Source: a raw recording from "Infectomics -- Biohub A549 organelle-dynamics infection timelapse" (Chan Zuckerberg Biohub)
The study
The archive collects 3D time-lapses of live A549 human lung adenocarcinoma cells carrying fluorescent organelle reporters, imaged on Mantis, a combined label-free and light-sheet fluorescence microscope, with or without virus. With this marker there are 8 uninfected fields (wells B1, B3) and 8 Zika virus fields (MOI 5; wells B2, C2).

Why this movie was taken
It is one uninfected control field, well B1, with no virus or vehicle added; it was not chosen for what it shows. Top: fluorescence, green = G3BP1, a cytosolic protein that gathers in stress granules. A viral sensor (magenta) is listed, but this well shows only background there, so its cells appear to lack it. Bottom: label-free phase of the same field, one plane. 100 frames, 10 min apart, from 15 to 31.5 h after the other wells were infected; 0.189 µm per pixel. Fluorescence is a projection that may not span the cells' whole depth, reduced in size, with gamma 0.7 and fixed contrast; the brightest parts can saturate. Bleaching, drift and focus are uncorrected. Fields of one well can overlap, so they are not independent replicates.

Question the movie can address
How do G3BP1 distribution and brightness, and cell shape, position and number, behave over time without infection?

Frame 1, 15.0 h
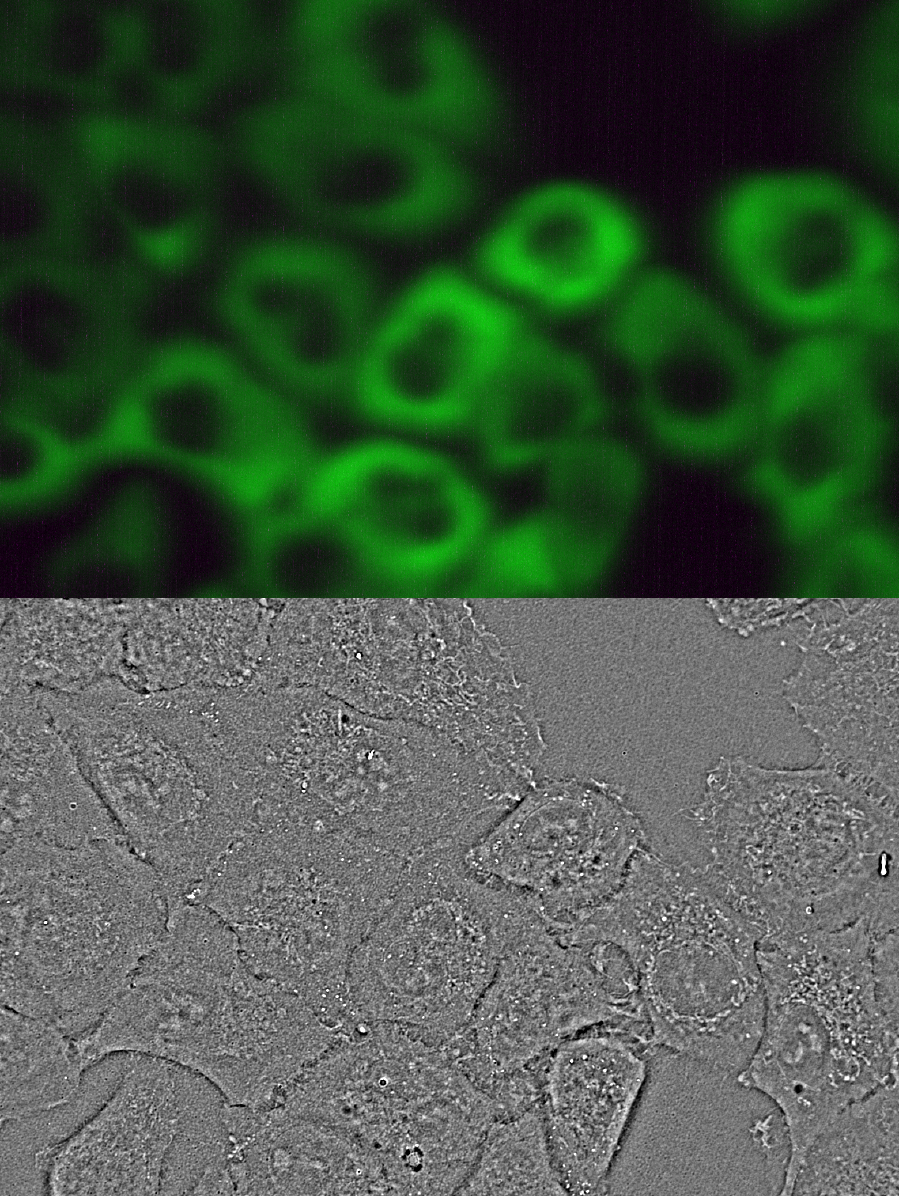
These A549 cells, a lung adenocarcinoma line of epithelial origin, form an incomplete monolayer, with cells abutting across most of the field and bare substrate left between some groups. Each carries labelled G3BP1, an RNA-binding protein that is normally dispersed through the cytosol. In other work, when stress blocks translation initiation, often through eIF2α phosphorylation, mRNAs released from ribosomes bind G3BP1 and drive it to condense into stress granules. Viruses can trigger or suppress this response, so this uninfected field asks how G3BP1 and the cells behave without Zika.

The cells now look unstressed: G3BP1 fills the cytoplasm smoothly and is largely excluded from the nuclei, leaving a dark center in most cells, and no bright foci stand out, although the soft fluorescence could hide small granules. G3BP1 signal differs severalfold between neighbours, probably from unequal reporter expression and cell thickness; compact cells such as the one bordering the upper gap are brightest, while the thin spread margins seen in phase barely register.

Phase shows intact nuclei, some with nucleoli, surrounded by granular organelles. Irregular, ruffled edges face the upper gap, suggesting active protrusion, while smooth concave edges bordering the lower gaps probably reflect actomyosin tension between adhesions. No cell is clearly dividing or dying.

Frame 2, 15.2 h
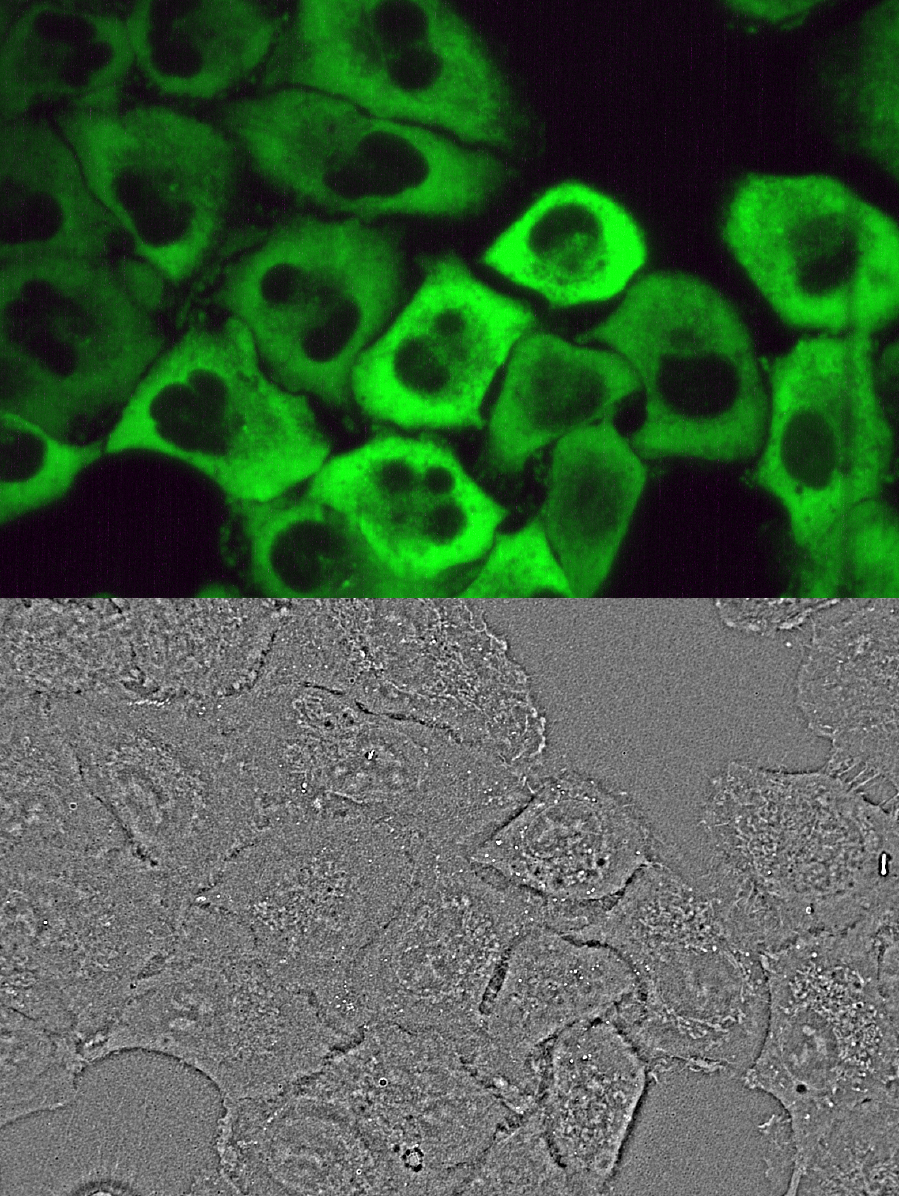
G3BP1 remains dispersed through the cytosol, and the sharper focus now supports the unstressed reading: the cytoplasm is finely mottled, with only one or two tiny specks in a few cells rather than many large stress granules. Small dark pits are probably vesicles or other organelles that exclude G3BP1. The brighter signal reflects focus, not new protein. The single dark centers noted earlier were partly blur, since several cells show paired or lobed G3BP1-poor areas. These could be lobed or multiple nuclei, or one nucleus partly overlaid by cytoplasm in the projection.

The clearest change is in the lower-left gap, where a thin, dim cell has withdrawn within about 10 minutes, leaving bare substrate and a curved edge at the field's bottom. Its neighbours' concave border barely moved, so this is local retraction, probably actomyosin-driven. Mitotic rounding or detachment could also explain it. Fine strands span a separation near the upper-right gap and may be retraction fibres.

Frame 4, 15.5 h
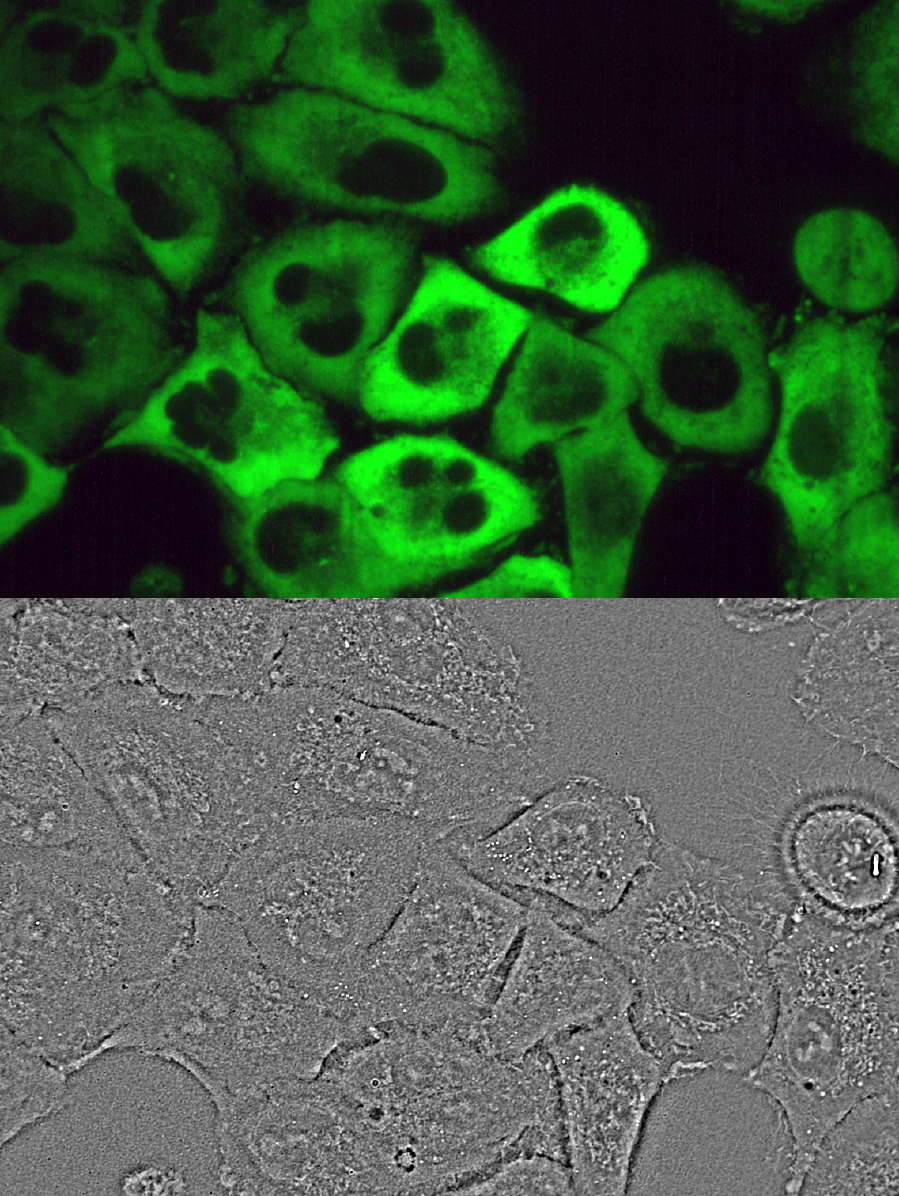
The spread cell beside the upper-right gap is almost certainly entering mitosis. It rounds up mostly within the first 10 minutes, then tightens into a smaller sphere with radiating fibres that mark where its margin had been attached. The strands noted earlier were probably the start of this. In other dividing cells, adhesion loss, cortical actomyosin tension and osmotic pressure drive such rounding. G3BP1 now fills most of the sphere, replacing the dark nucleus, so the nuclear envelope has probably broken down. A faint darker midline could be a metaphase plate, but a similar stripe crossed this area before. No granules form.

Mitotic rounding now looks more plausible for the lower-left withdrawal too, since its curved edge also had fine fibres; a granular, weakly G3BP1-positive margin has since appeared there.

Below the bright compact cell, two dim neighbours repeatedly deform and shift contacts. The three-part G3BP1-poor pattern in one bright cell persists, favouring lobed or multiple nuclei.

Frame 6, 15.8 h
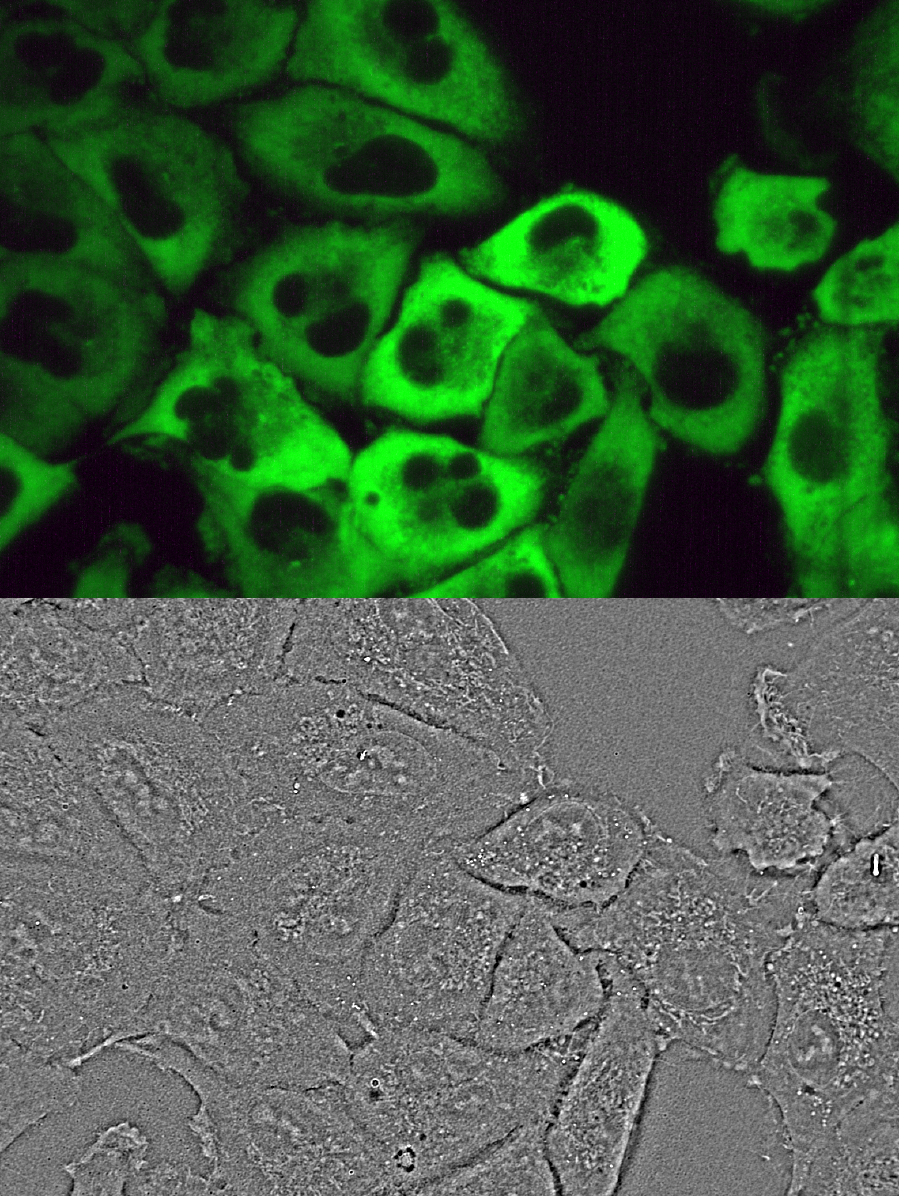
The mitotic cell completes division. Within 10 minutes the sphere elongates and pinches into a dumbbell, so anaphase began and a cleavage furrow formed in that interval. Ten minutes later two daughters lie clearly apart, flattening with jagged, ruffled margins. In other cells, an actomyosin ring drives this furrow, and renewed adhesion and Rac-driven actin assembly power re-spreading. The division axis suits the faint midline being a metaphase plate, though the persistent stripe leaves that unproven. Small, irregular G3BP1-poor areas return in both daughters, so nuclear envelopes are probably reforming and excluding G3BP1 again. Its signal stays diffuse throughout, with no obvious granules.

The nearby thin cell's ruffled edge reaches into the same gap. In the lower-left gap, a G3BP1-positive cell spreads a ruffled sheet upward, consistent with post-mitotic re-spreading, but its body is out of view.

The dim cell beside the lower gap lets go of its neighbours, rounds its end, then pushes a narrow tip back between them: motile contact remodelling rather than division.

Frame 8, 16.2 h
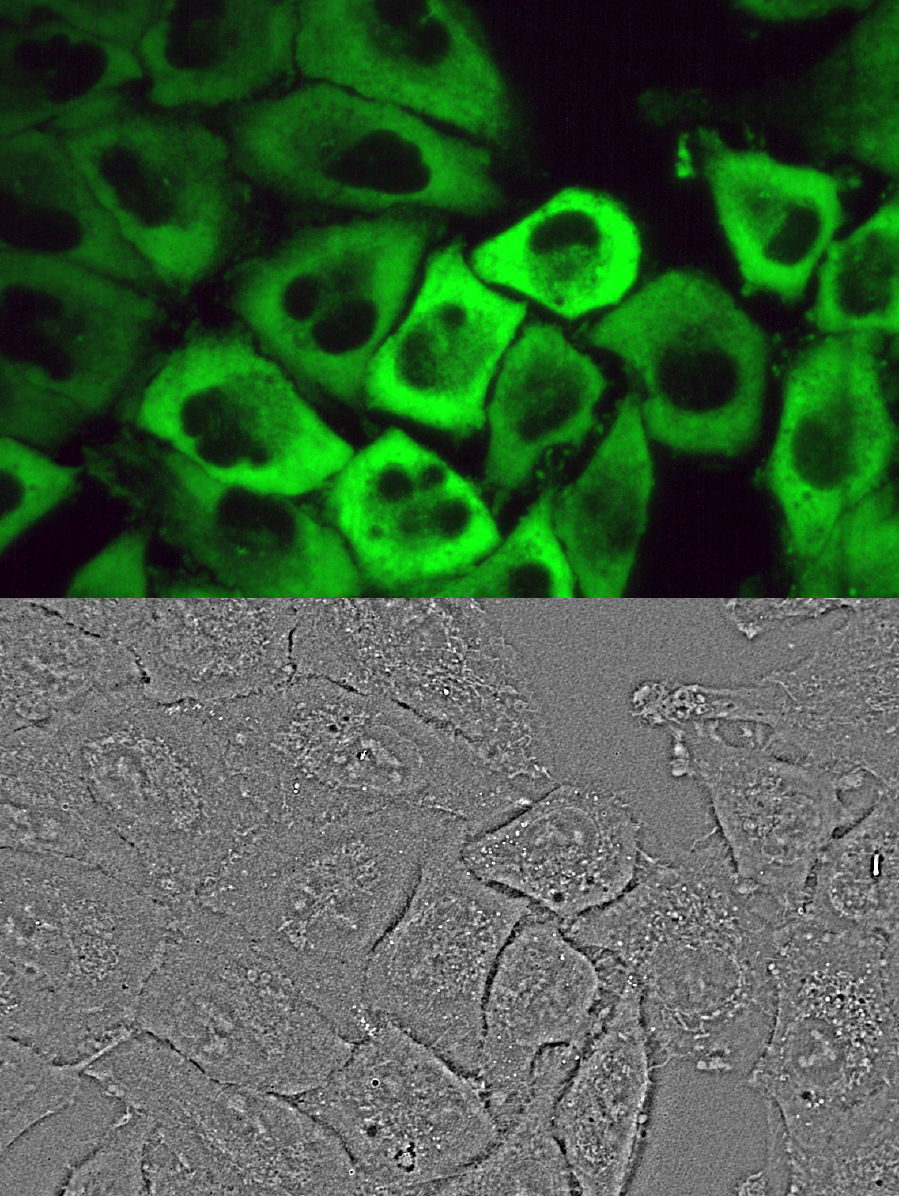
The two daughters are re-entering interphase: each now excludes G3BP1 from one well-defined nucleus, so nuclear envelopes and selective import are probably working again within about 20 to 30 minutes of cleavage. This strengthens the earlier reading of division. The upper daughter grows from a jagged disc into a spread, angular cell, while its thin neighbour drives a long protrusion with a ruffled tip into the gap.

Elsewhere, neighbours trade territory. Beside the lower-left gap, the bright cell with the lobed nucleus keeps its long tail until 16.0 h, then withdraws it within 10 minutes, while the dim cell beneath pushes a ruffled sheet across the bare substrate. The cell with the multipart nucleus likewise pulls in its pointed end, and a dim neighbour extends into the space. Adhesion release and actomyosin contraction, coupled to actin-driven protrusion, probably explain this.

G3BP1 stays diffuse. Specks between cells lie outside cell bodies, so they are probably retraction remnants or membrane protrusions, not stress granules.

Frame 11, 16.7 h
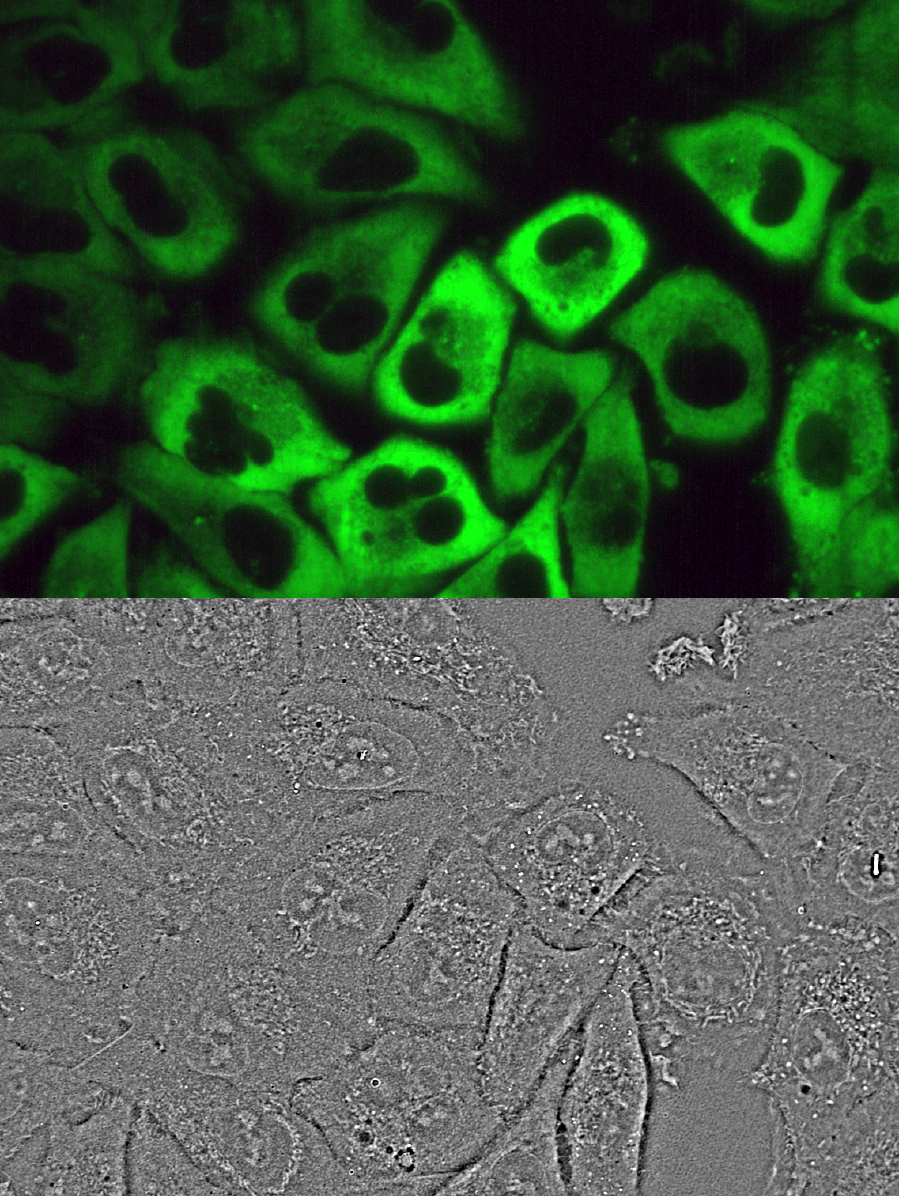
The two dim cells below the bright compact cell break and rebuild their contacts within half an hour. Both pull in within 10 minutes, opening gaps bridged by fine fibres; the narrow lower cell loses its pointed tip, leaving scattered specks. By 16.5 h both are extending again, and by 16.7 h the narrow cell wedges back between its neighbours. Repeated retraction and regrowth without division suggests alternating actomyosin contraction and actin-driven protrusion, probably paced by local adhesion turnover.

The upper daughter keeps spreading and now reaches into the gap, where its thin neighbour's long protrusion has withdrawn. Its G3BP1-free nucleus is larger and phase shows nucleolus-like bodies, consistent with chromatin decondensation and nuclear import after mitosis.

A persistent G3BP1 speck lies beside that nucleus, and other cells contain a few tiny ones; these could be small condensates, but no widespread granule response follows. The crisper nuclei elsewhere mostly reflect a focus change, though the separate, rounded compartments strengthen the multinuclear or lobed reading.

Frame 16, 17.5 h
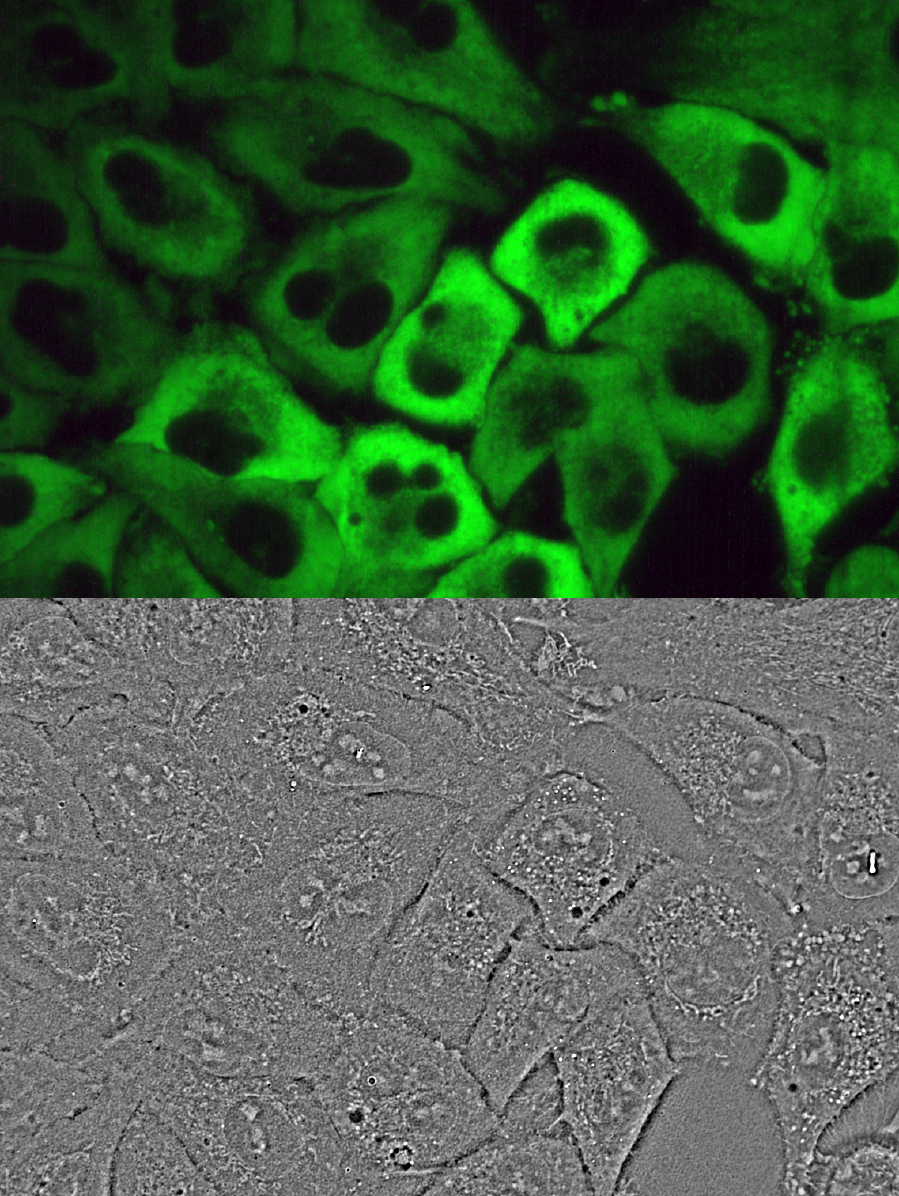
Another cell is probably entering mitosis, at the lower-right edge beside the lower gap. It is spread until 17.2 h, pulls back by 17.3 h leaving parallel fibres on bare substrate, and has a smooth, rounded outline by 17.5 h, as the first mitotic cell did.

Around the upper gap, cells are closing the space. The thin cell's ruffled front advances along its top, while the upper daughter extends a narrow, knobbly process that reaches the opposing monolayer between 17.2 and 17.5 h, enclosing a lens-shaped patch of bare substrate. Actin-driven protrusion probably powers both. The daughter's nucleus, still bean-shaped at 16.8 h, is notched at 17.2 h and smoother again by 17.5 h, perhaps bent by cytoskeletal forces as the cell elongates.

Below, the narrow dim cell pulls in its upper tip within 10 minutes and becomes a compact diamond. Its partner reaches toward the large round neighbour, withdraws by 17.0 h, then rebuilds a broad contact by 17.5 h. The bright cell at the bottom retracts its long point, and a triangular opening appears, closes and reopens, so these contacts remain unstable.

G3BP1 stays dispersed. The speck beside the daughter's nucleus is no longer evident, which weakens the condensate reading, though defocus could hide it.

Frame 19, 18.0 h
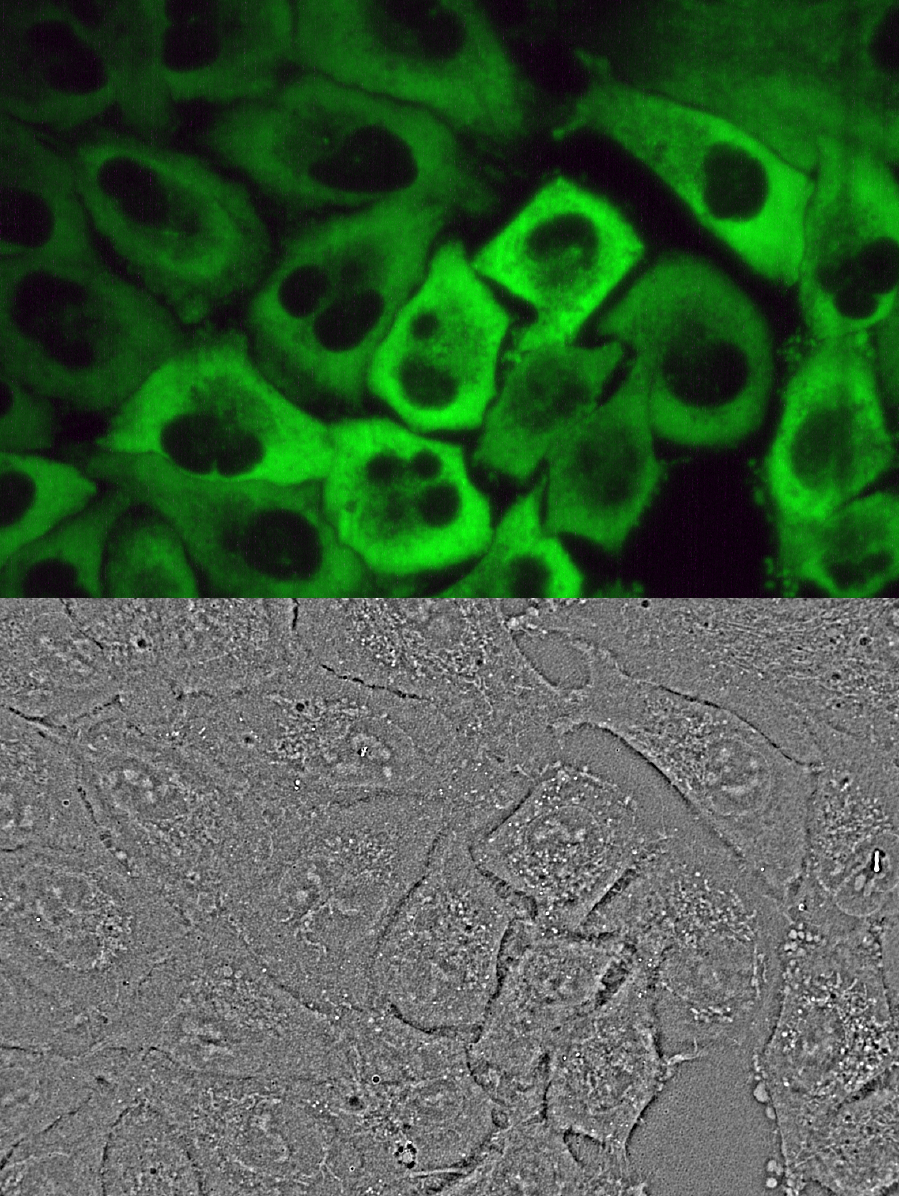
A second division is probably finishing at the lower-right edge, beside the lower gap. The smooth, rounded cell there becomes strongly lobed and blebbed at 17.7 h, then flattens against its neighbour by 18.0 h as patchy G3BP1-poor areas appear. This fits late cytokinesis, when cortical tension drives blebbing before cells re-adhere and rebuild nuclei. Re-spreading argues against apoptosis, but no furrow or sister is visible, so motile rounding remains possible.

The two dim cells again detach from their round neighbour at 17.7 h, and the narrow one contracts into a fibre-fringed polygon. Contact returns by 17.8 h, but the upper cell partly peels away again by 18.0 h. Meanwhile the bright compact cell broadens its lower tip into a foot against that cell.

In the upper gap, the thin cell's ruffled front withdraws, opening an oval bare patch, so the earlier gap closure partly reverses. The daughter elongates and its process moves upward. Its nucleus indents at 17.7 h and recovers, supporting transient mechanical deformation.

G3BP1 remains dispersed throughout.

